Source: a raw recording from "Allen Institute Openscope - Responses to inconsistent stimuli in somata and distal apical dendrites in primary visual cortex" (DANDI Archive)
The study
Mice were habituated to head-fixation on a running disc and to consistent visual sequences. Inconsistent events were then introduced over several sessions during two-photon imaging of pyramidal neurons in primary visual cortex, in one of four planes (cell bodies or distal apical dendrites, layer 2/3 or layer 5), to ask how the two compartments respond and whether this changes with experience.

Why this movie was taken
It is one of many recordings, not chosen for what it shows; session 2 of 3 for male mouse 433451 (Rbp4-Cre_KL100;Camk2a-tTA;Ai93, 104 days), awake. The plane, 20 µm deep, holds distal apical dendrites of layer 5 pyramidal neurons with GCaMP6f (brighter when calcium rises). Left: fluorescence, fixed contrast. Right: dF/F against each pixel's median in the clip, 0% black to +123% white, dim pixels damped. Squares flow leftward at 50 degrees/s throughout; 25% reverse from 15.5 to 18.5 s. Recorded running speed is 0; pupil diameter varies between 0.28 and 0.53 mm (2 s means). The 160 frames cover 47.58 s, about 0.3 s apart, each averaging 9 raw frames, so faster changes are blurred. Pixels 1.04 µm. Motion-corrected by the authors, slightly smoothed; orientation may be rotated or mirrored.

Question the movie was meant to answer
Does calcium in these dendrites change during the clip, where and when, and is there any relation to the inconsistent flow or the pupil?

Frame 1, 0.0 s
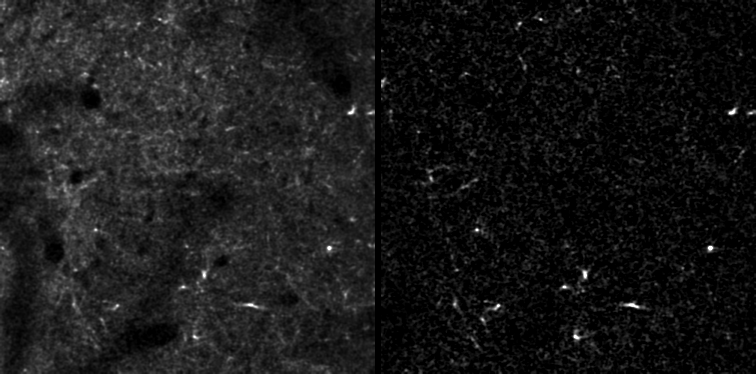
The tissue is layer 1 of visual cortex, where layer 5 pyramidal neurons spread their distal apical tufts among local and long-range axons. Thin dendrites fill the plane as a dim mesh, interrupted by dark gaps and bands that are probably blood vessels. In other work, these branches combine feedback and neuromodulatory input with sensory drive relayed from the cell body. Calcium enters through NMDA receptors and voltage-gated channels during local dendritic spikes, broader tuft plateaus or back-propagating action potentials, and GCaMP6f reports it with a decay of several hundred milliseconds. The experiment asks whether squares moving against the learned flow engage these branches differently; pupil size offers a rough readout of arousal.

At the start, during consistent flow and with the mouse stationary, activity is sparse. About ten short segments and spots already hold calcium above their clip medians, including a stretch roughly 30 µm long and several compact spots nearby, while most of the mesh stays near baseline. The spots are probably branches crossing the thin plane, so separate ones could belong to one tuft sharing a single event. Because the rise came before the clip, one frame cannot show whether they became active together or which kind of spike caused it.

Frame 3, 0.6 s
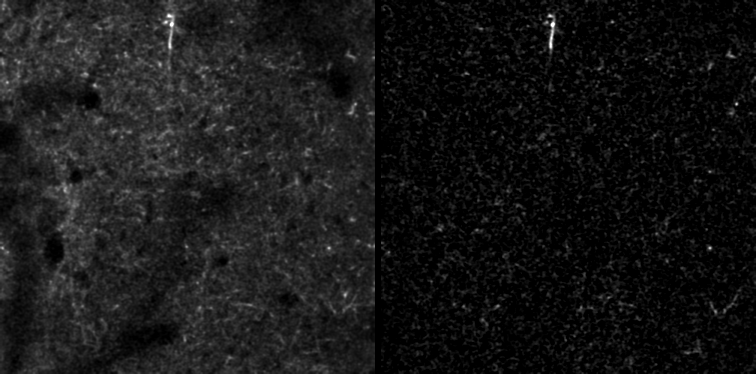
A new layer 5 branch enters a calcium event while the earlier set falls back. By 0.6 s, a process about 45 µm long with a few bead-like swellings stands far above its median, though it was near baseline at 0.3 s. Calcium along such a length would fit a dendritic spike or plateau in one branch, or tuft invasion by a back-propagating action potential. The beads may be branch points or spines, but this resolution cannot tell.

The initial spots and segments dim slightly by 0.3 s, then most drop to baseline or a faint trace by 0.6 s, losing half to four-fifths of their signal in that step. GCaMP6f decay can account for this. The resting mesh and the vessels keep their pattern, so movement of the tissue is not needed to explain either the losses or the new branch, and the common fall of the first set supports a shared event. One compact spot near the field edge outlasts the others, probably because it belongs to a different cell or keeps receiving calcium. Flow is still consistent, so the reversal is not the trigger.

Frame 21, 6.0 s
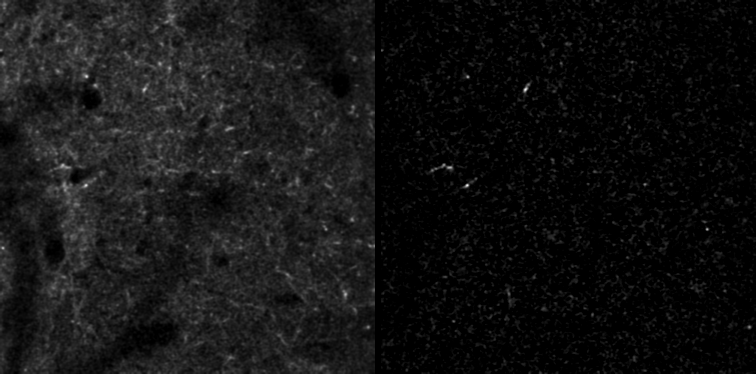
Layer 5 tufts are producing sparse, brief calcium events in changing branches, with no field-wide rise. The long process active at 0.6 s is near baseline by 1.5 s, when three short segments hold calcium. A curved branch about 35 µm long follows at 2.4 s, two bright pieces near the field edge at 3.3 s, and three separated segments at 4.2 s. Almost nothing stands out at 5.1 s; by 6.0 s two segments beside a vessel and a short one elsewhere are active.

Most are gone at the next 0.9 s sample, which fits brief entry and GCaMP6f decay. Some branches recur. The pair at the field edge is the pair that was bright at 0.0 s, silent in between, and a segment active at 1.5 s lies within the curved stretch active at 4.2 s. Mesh and vessels hold their pattern, so these flashes are calcium. In single layer 5 tufts of V1, only about 3% of transients were confined to one imaged branch (PMC6974354). Segments that light together may therefore be one tuft crossing the plane, although they could also belong to different cells. All this precedes the reversal, giving a baseline of ongoing activity.

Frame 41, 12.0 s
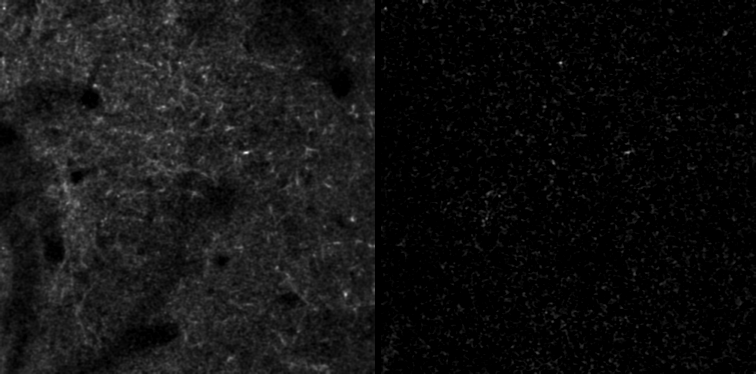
Layer 5 tufts keep producing isolated calcium events, and one set of three segments now repeats. The pair beside the vessel at 6.0 s is down by 6.9 s, when two segments about 10-15 µm long and a faint bent process brighten together. These are the three that fired at 4.2 s, roughly 100 µm apart, so they probably belong to one tuft that crosses the plane several times, or to cells driven together. Little remains at 8.1 s. At 9.0-9.3 s a compact spot and several pieces at the field edge appear; 9.9 s is almost silent. A thin process near one corner is weakly active at 10.5-10.8 s, and a spot near another is bright at 11.1 s and faint at 12.0 s.

One of the three segments also rises alone: after 6.9 s it is near baseline at 8.1 s, faint at 9.0 s and moderately raised at 12.0 s. Local input, or weaker spiking of the parent neuron that stays below detection in the other segments, could do this. The mesh and vessels do not change with these recurrences. With flow still consistent, they occur without a reversal.

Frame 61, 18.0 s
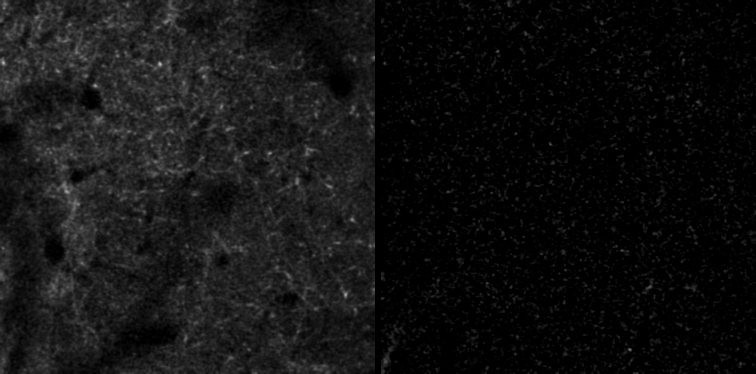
Layer 5 tufts fire one set of branches just before the reversal and another as it begins, then fall nearly silent while it continues. At 12.3 s the three segments from 4.2 and 6.9 s brighten together a third time. Two thin processes hold calcium by 12.9 s, scattered spots follow at 14.1 s, a process beside a vessel at 14.7 s and a curved piece at the field edge at 15.0 s. Little stands out at 15.3 s.

At 15.6 s, in the first frame of the reversal, a bent process tens of micrometres long, several separate segments and a compact spot rise, mostly on one side of the field, and many are brighter at 15.9 s. By 16.2 s the bent process remains while an arched segment, a hook and two spots take over. That second group, and several members of the first, were bright together at 0.0 s, so the reversal coincides mainly with the return of familiar sets. Almost nothing remains from 17.1 to 18.0 s.

The timing allows a response to the onset, and no earlier frame since the first second was as active. But these sets have also fired without a reversal, and one burst cannot exclude coincidence. The pupil stays near 0.3 mm, so an arousal change is not evident.

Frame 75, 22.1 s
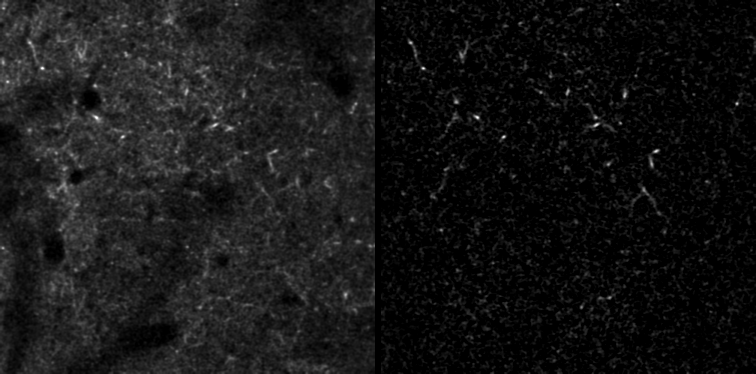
Layer 5 tufts leave their silence as the reversal ends, with a string of small events that widens about 3.6 s later. At 18.6 s, just after consistent flow returns, only a few small spots hold calcium. At 18.9 s four segments within about 65 µm fill together and have nearly cleared by the next frame, as one spiking tuft would do. The timing allows a response to the switch, but it happens once.

After near silence at 19.5 s, two compact spots, one joined to a short process, flare at 19.7-20.0 s. At 20.3 s the three segments last seen together at 12.3 s fire a fourth time, which strengthens the view that they form one unit. At 21.2-21.5 s several thin processes and a curved piece at the field edge rise, including edge branches active at 15.0 s. The curved branch of 2.4 s, about 40-45 µm long, returns at 21.5 s. By 22.1 s these have faded and a different set is active across the other half of the field: forked branches, short segments and a faint, longer trace.

The forks suggest calcium spreading through branch points, as in a plateau or tuft invasion by somatic spikes. Several tufts probably share a network or arousal drive. The delay argues against a direct response to flow restoration for this last cluster.

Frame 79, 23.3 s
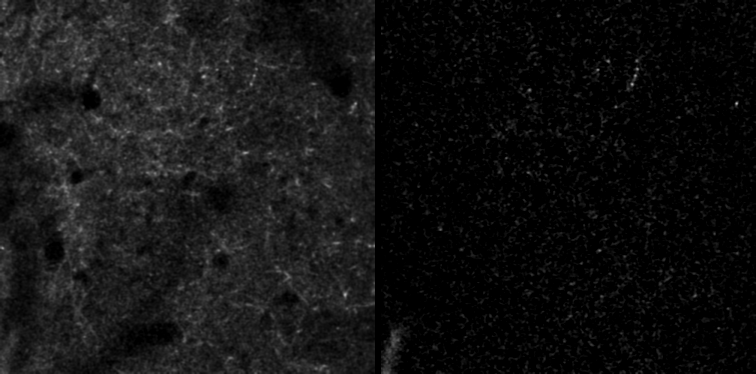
A group of layer 5 branches now shares a large calcium event, the strongest of this interval, then falls silent. By 22.4 s a V-shaped branch, a crooked process about 50-60 µm long beside a small vessel, a bent process and two other segments brighten together. Several were faint at 22.1 s, while the forks and short segments farther across the field have faded, so that frame caught two sets in succession. The rising branches span nearly 200 µm, which could fit one tuft in a plateau or invaded by somatic spikes, but several cells could also have fired together. At 22.7 s calcium remains mainly in their brightest, thicker stretches, probably because these began higher or clear calcium more slowly, and by 23.0 s it is gone. Two steps of GCaMP6f decay suffice for that loss; the mesh and vessels hold their pattern.

A thin beaded process elsewhere rises weakly from 23.0 s and is still raised at 23.3 s, probably a modest calcium rise in one thin dendrite. The mean pupil widens from 0.28 mm before 22 s to 0.36 mm after it, so this event may share an arousal drive. At about 4 s after consistent flow returned, a direct switch response is unlikely.

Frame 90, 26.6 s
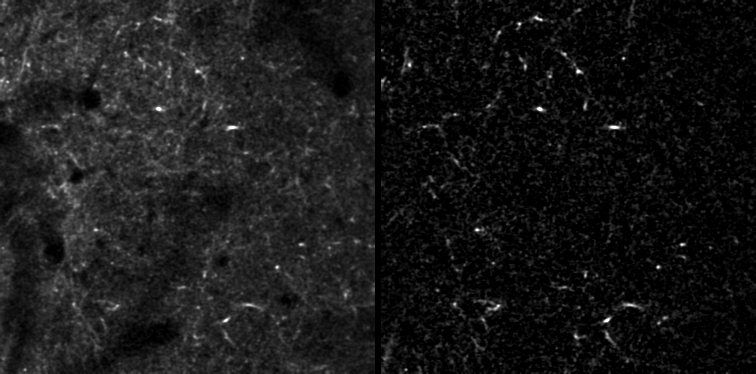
Layer 5 tufts stay almost silent for about three seconds, then take part in the most widespread calcium event so far. The beaded process persists to 23.9 s and is nearly gone by 24.5 s, with its beads in fixed places, so a weak, lasting calcium rise in one thin dendrite is likely. Little else stands out through 26.3 s.

By 26.6 s, within one 0.3 s step, a long arched branch, a curved descending process, several thin branches near the vessels and many compact segments have risen together across most of the field. Many of them were together before: about a third of this active area was also active at 0.0 s, and a fifth at 15.6 s. A largely fixed population of branches is therefore being recruited again. The spread probably involves several tufts driven by shared network input. Tuft plateaus or back-propagating spikes could both fill branches this way.

The pupil begins to widen about now, from 0.31 to 0.35 mm between 2 s means, so rising arousal, or a movement that wheel speed would miss, may supply the drive. At about 8 s after the reversal ended, a direct flow response is unlikely.

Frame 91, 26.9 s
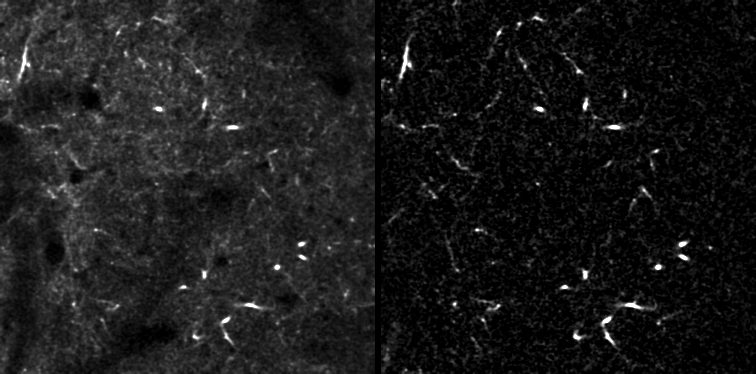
The widespread event is still building, with calcium rising further in many layer 5 branches while others have levelled off. In one group roughly 150 µm across, the arched process, the oblique and descending pieces beneath it, a small hook and several compact spots brighten in place. A faint neighbour of one spot becomes its equal. A process about 50 µm long near the field edge also rises steeply. An inverted-V branch and a short bent piece now join; they and their neighbours are the forks and short segments that fired together at 22.1 s, so a set already seen as a unit is recruited one step after the rest.

GCaMP6f rises quickly, so this growth probably reflects continued spiking or a tuft plateau, although an event starting late in the previous averaged frame would look similar. The grouped pieces could be one tuft crossing the plane repeatedly. The high arched branch and a small hooked piece elsewhere change little, and part of the curved descending process dims as its lower end brightens. Such staggered timing favours several tufts or branches recruited by a shared drive.

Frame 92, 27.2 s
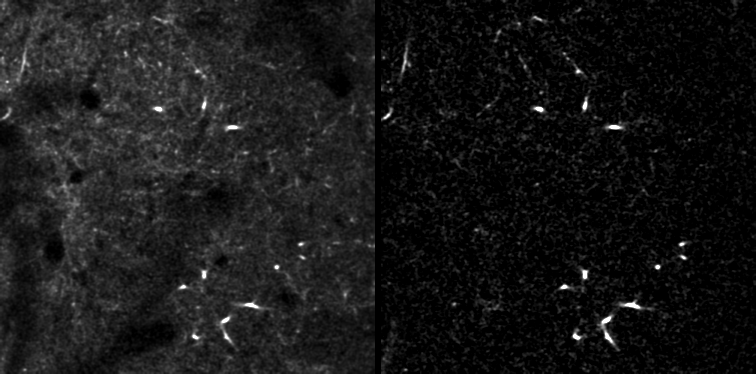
The widespread event is now breaking up: many layer 5 branches lose calcium while a smaller set holds it. The process about 50 µm long near the field edge falls steeply, the beaded and bent thin processes around the vessels fade to traces or vanish, and the inverted V almost disappears. The arched, oblique and descending pieces, with their nearby hook and spots, stay bright, as do three compact segments across the field.

Branches in this clip typically lose about half their signal in one 0.3 s step, yet the arch, the hook and some of the compact segments have lost almost none. Calcium entry has therefore probably continued in them, through sustained spiking or a longer plateau. The paired spots and their neighbour shrink while the arch persists, which weakens my suggestion that all these pieces belong to one tuft.

A short curved piece at the field edge, faint at 26.9 s, brightens against this trend, probably in another branch recruited late.

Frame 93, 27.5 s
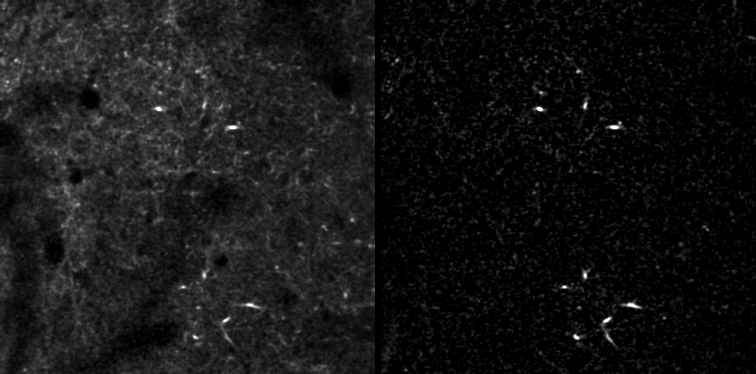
The widespread event is now fading, as even the layer 5 branches that held calcium longest begin to clear it. In the persistent group, the arched, oblique and descending pieces narrow and dim, as do the hook and two compact segments above them. Across the field, two compact segments stay bright while a third fades. The arch, the hook, the oblique and descending pieces and the segments keep roughly 45-70% of their signal over this step, the usual rate in this clip, so calcium entry has probably stopped or weakened rather than continued at full strength.

The paired spots and their neighbour have nearly vanished while the nearby arch persists, further weakening the case for one shared tuft, although branches of one tuft can also clear calcium at different rates. The high arched branch, the long process near the field edge and the late curved piece are also gone. Losses to a quarter or less in one 0.3 s step occur elsewhere in the clip too, and the mesh and vessels keep their pattern, so GCaMP6f decay after spiking stops is explanation enough.

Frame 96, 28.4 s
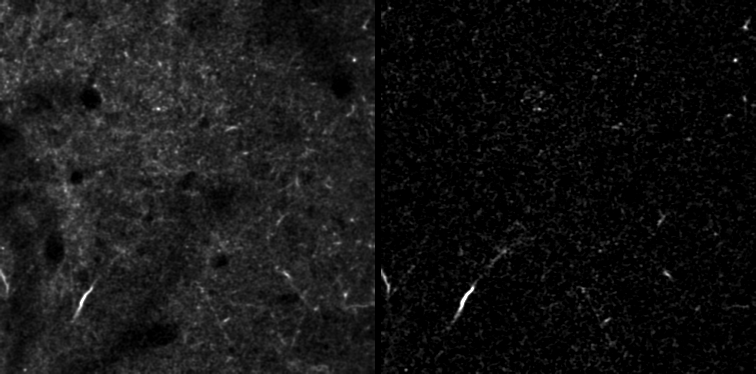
Some layer 5 branches rebound before fading again, so the widespread event does not end in one sweep. By 27.8 s the persistent set is down to traces, and the curved branch seen at 2.4 and 21.5 s is active again elsewhere. At 28.1 s the oblique and descending pieces, and compact segments about 200 µm away across the field, brighten together, while the arch, hook and spots beside them do not. Mesh and vessels are unchanged, so this is renewed calcium entry, and it splits the earlier group into two units that can fire apart. New segments near the far edge join at 28.1 s, then most dim by 28.4 s.

A process about 45 µm long beside a vessel is raised at 28.1 s and intense by 28.4 s, with a weaker oblique continuation; a piece at the field edge brightens with it. The same two had risen together, more weakly, at 14.7 s. A dendritic plateau or somatic spikes invading the branch could fill it; the weaker stretch may hold less calcium or run out of focus. About 10 s after the reversal ended, ongoing activity is likelier than a direct flow response.

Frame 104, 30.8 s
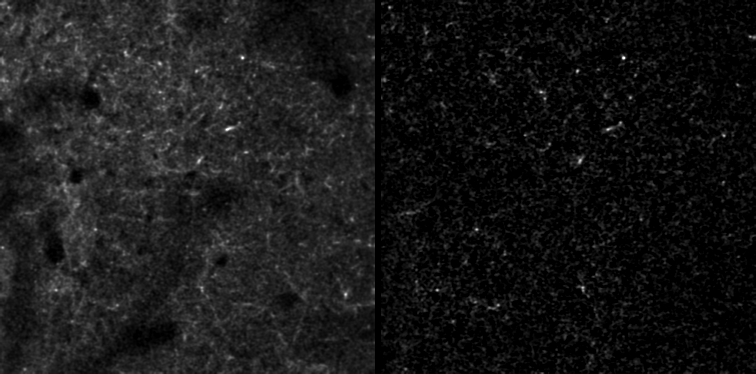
Layer 5 tufts return to sparse activity after the intense branch event, with no second widespread rise. The long process beside the vessel keeps about a quarter of its signal at 28.7 s and is gone by 29.3 s, while its oblique continuation and the field-edge process also fade. GCaMP6f decay after spiking stops can account for this, since the mesh and vessels do not change.

Meanwhile other branches take brief turns: a small hooked piece at 28.7 s, then at 29.3 s the curved branch about 40 µm long that had also fired at 27.8 s, which leaves a faint trace through 29.9 s. The short segments that flicker at 29.6 s are the forked set of 22.1 and 26.9 s, active together a third time. 30.5 s is nearly silent before scattered pieces rise weakly at 30.8 s. One compact spot, raised from 29.6 s onward, had flashed at 18.3-18.9 s in the same place, so repeated local activity, perhaps in a spine or bouton, is likelier than drift.

The resting mesh itself is slightly brighter than before 26 s, while the pupil has widened to above 0.4 mm. With flow unchanged, these look like ongoing events.

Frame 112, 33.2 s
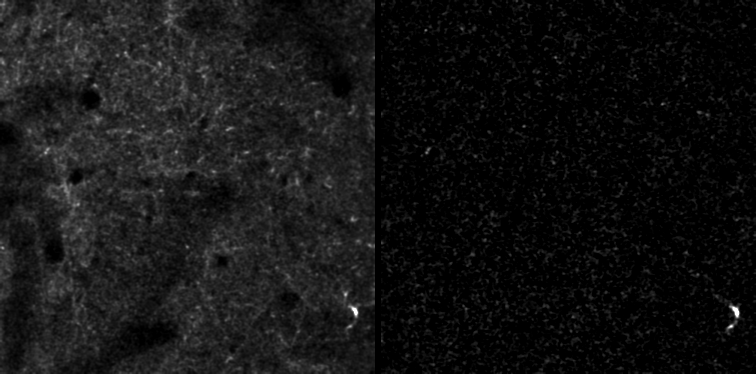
Layer 5 tufts quieten, then share another wide event, out of which one branch near a field corner becomes intensely active. The scattered pieces from 30.8 s fade, although a thin forked process near the vessels sharpens at 31.1 s and the forked set of 29.6 s returns at 31.1-31.4 s. Little stands out at 31.7-32.0 s; the spot that had persisted since 29.6 s is gone.

At 32.3 s faint segments rise at one side of the field, and by 32.6 s many are bright across it: parts of the high arched branch, oblique processes, compact spots and a row of beads. Much of this set also fired at 0.0, 15.6 and 26.6 s. In the same frame a curved branch about 35 µm long near the corner goes from faint to very bright. By 32.9 s the wide set has largely cleared and the curved branch seen at 29.3 s fires once more far across the field. At 33.2 s only the corner branch stays bright.

Since it began with a shared event, the corner branch need not be a local spike; it may be one tuft spiking longer than the rest, with most of its branches outside the plane. With flow unchanged for over 14 s, this looks spontaneous.

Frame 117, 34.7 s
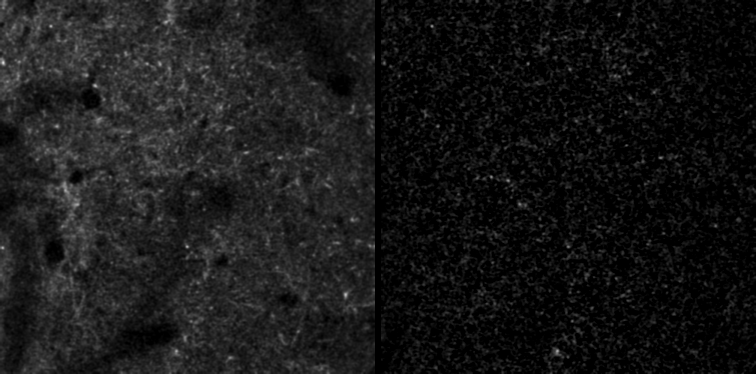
The layer 5 tufts return to near silence as the branch event near the field corner collapses. The curved branch keeps about a fifth of its calcium signal at 33.5 s and none that stands out by 33.8 s. It had kept most of its signal over the step before, so calcium entry probably continued until about 33.2 s and then stopped. The loss is at the fast end for this clip but not exceptional, and the mesh and vessels do not shift, so GCaMP6f decay can explain it.

Only weak, local signals follow: a compact spot at 33.5 s that fades by 33.8 s, another beside a vessel at 33.8 s, and a beaded row about 25 µm long that is clearest at 34.1 and 34.4 s and faint by 34.7 s. The row is probably a thin dendrite with a modest calcium rise. No wider recruitment follows the corner branch: it was the last survivor of the shared event at 32.6 s rather than the start of another.

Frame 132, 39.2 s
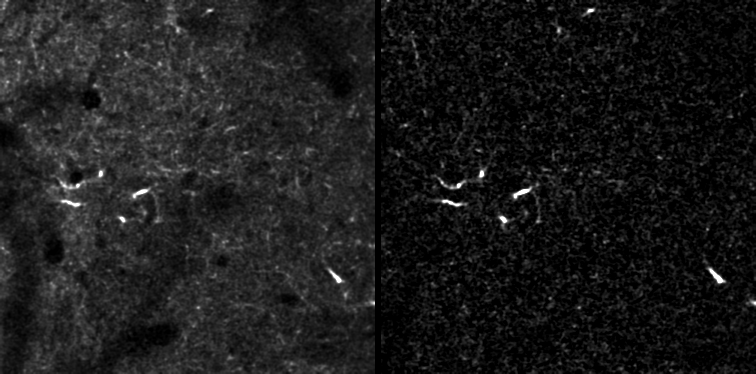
Individual layer 5 branches stay sparse for about three seconds while the mesh around them brightens, then several join a strong calcium event more than 20 s after the reversal ended. At 35.0 s the dim mesh rises across the field with few distinct branches, as many weakly active fine dendrites would produce. Weak spots follow, and at 38.0 s the edge branches of 15.0 and 21.5 s fire again.

The new event builds in steps. At 38.6 s the recurring curved branch is strongly active, at 38.9 s a segment well across the field is already bright, and by 39.2 s a curved process about 50 µm long around a small vessel, a segment just beneath it, a thicker oblique piece and compact spots hold high calcium within roughly 120 µm. Pieces at two field edges are bright too. The close group could be one tuft crossing the plane repeatedly during a plateau or somatic spiking; the distant segment, leading by 0.3 s, probably belongs to another cell under shared drive. The thin descending process beside the group, faint at 36.2 s, is the recurring curved branch, so its returns are calcium events.

The pupil reaches its widest here, averaging 0.53 mm from 38 to 40 s, which fits heightened arousal without proving it the cause.

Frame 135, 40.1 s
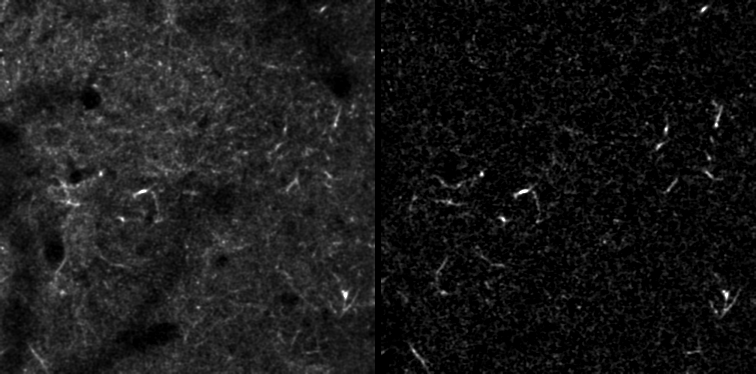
The close group of layer 5 branches holds high calcium for at least 0.6 s, then begins to clear it after a second set has become active across the field. Through 39.8 s the curved process around the small vessel, the segment beneath it, the oblique piece and the nearby spot stay bright, which fits repeated spiking or a long plateau. At 39.8 s thin branches appear around them, one seeming to link the curved process to the segment below, which strengthens the case that these two share a tuft. A short bent branch below flares in the same frame, and five or so thin segments rise 200-300 µm away, probably in other cells recruited later.

By 40.1 s the close group and bent branch fade sharply, while the far segments persist. The descending process dips at 39.5-39.8 s and returns as its neighbour fades. The mesh and vessels hold steady, and this branch has fired repeatedly on its own, so a separate calcium event is likelier than drift. The distant segment that led the event fades as a wedge-shaped structure about 25 µm from it brightens, probably a different branch recruited late. Neither set matches the branches of the earlier shared events, so a different population of branches is engaged here.

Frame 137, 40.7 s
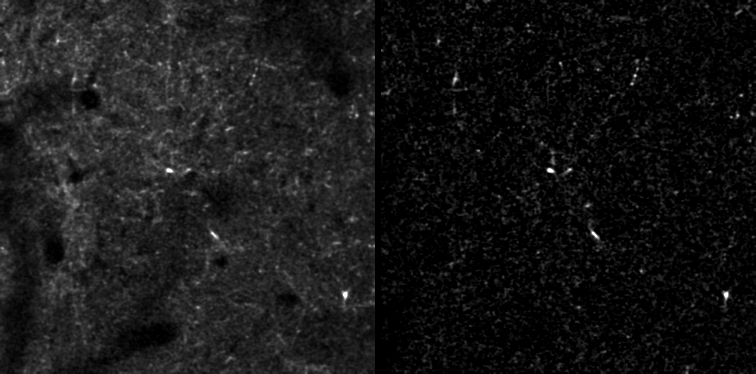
Most layer 5 branches of both recent sets lose their signal within one 0.3 s step, while a few others near the field centre take over. By 40.4 s the curved process, the segment beneath it and the distant branches have vanished or left faint traces, and even the bright oblique piece keeps only about a third of its signal. The close group was already clearing at 40.1 s, so GCaMP6f decay with no further spiking can account for its loss; the mesh and vessels hold their pattern.

In that same step, two compact spots and a segment about 15 µm long appear, and the segment and stronger spot stay bright at 40.7 s. They are probably newly active branches, which would continue the relay from one set to the next. A wedge-shaped structure near a field corner, where thin processes meet, already active at 40.1 s, swells and brightens at 40.4 s, then shrinks, as a branch point might during renewed spiking. A beaded row and thin processes beside a vessel appear last. The row is the beaded process of 23.0-24.2 s, its beads in the same places, so it is probably one thin dendrite active again.

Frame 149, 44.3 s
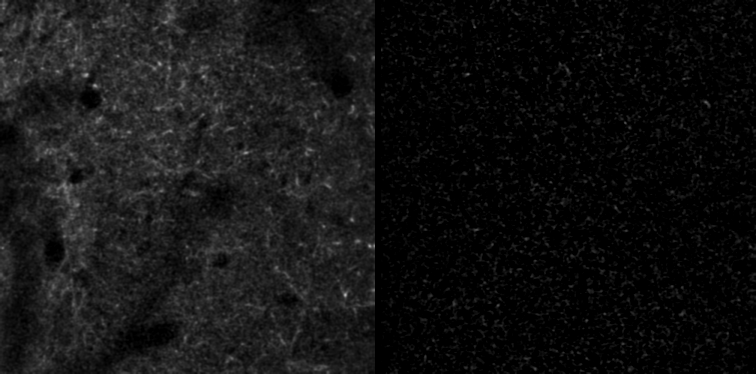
Layer 5 tufts clear the remaining calcium and settle into near silence, about 26 s after the reversal ended. By 41.3 s the bright spot and segment near the field centre are at baseline, and the wedge near the field corner keeps only a trace. The wedge's resting outline stays visible through 44.3 s without rising again, so its earlier flare was a calcium event.

The beaded row persists at 41.3 s, fades by 41.9 s and is gone by 42.5 s, a longer signal than one GCaMP6f transient, so this thin dendrite probably received calcium repeatedly.

At 41.9 s thin processes and arcs near one field edge brighten together. The same edge branches fired at 15.0, 21.5 and 38.0 s, so this is their fourth shared calcium event, perhaps of a single tuft lying mostly beyond the edge. At 43.1 s a weak process about 20 µm long appears where the central segment had been bright, perhaps the same branch briefly active again. Almost nothing stands out afterward. The mesh is back to its early level and the pupil has narrowed to about 0.4 mm, so the active period has passed.

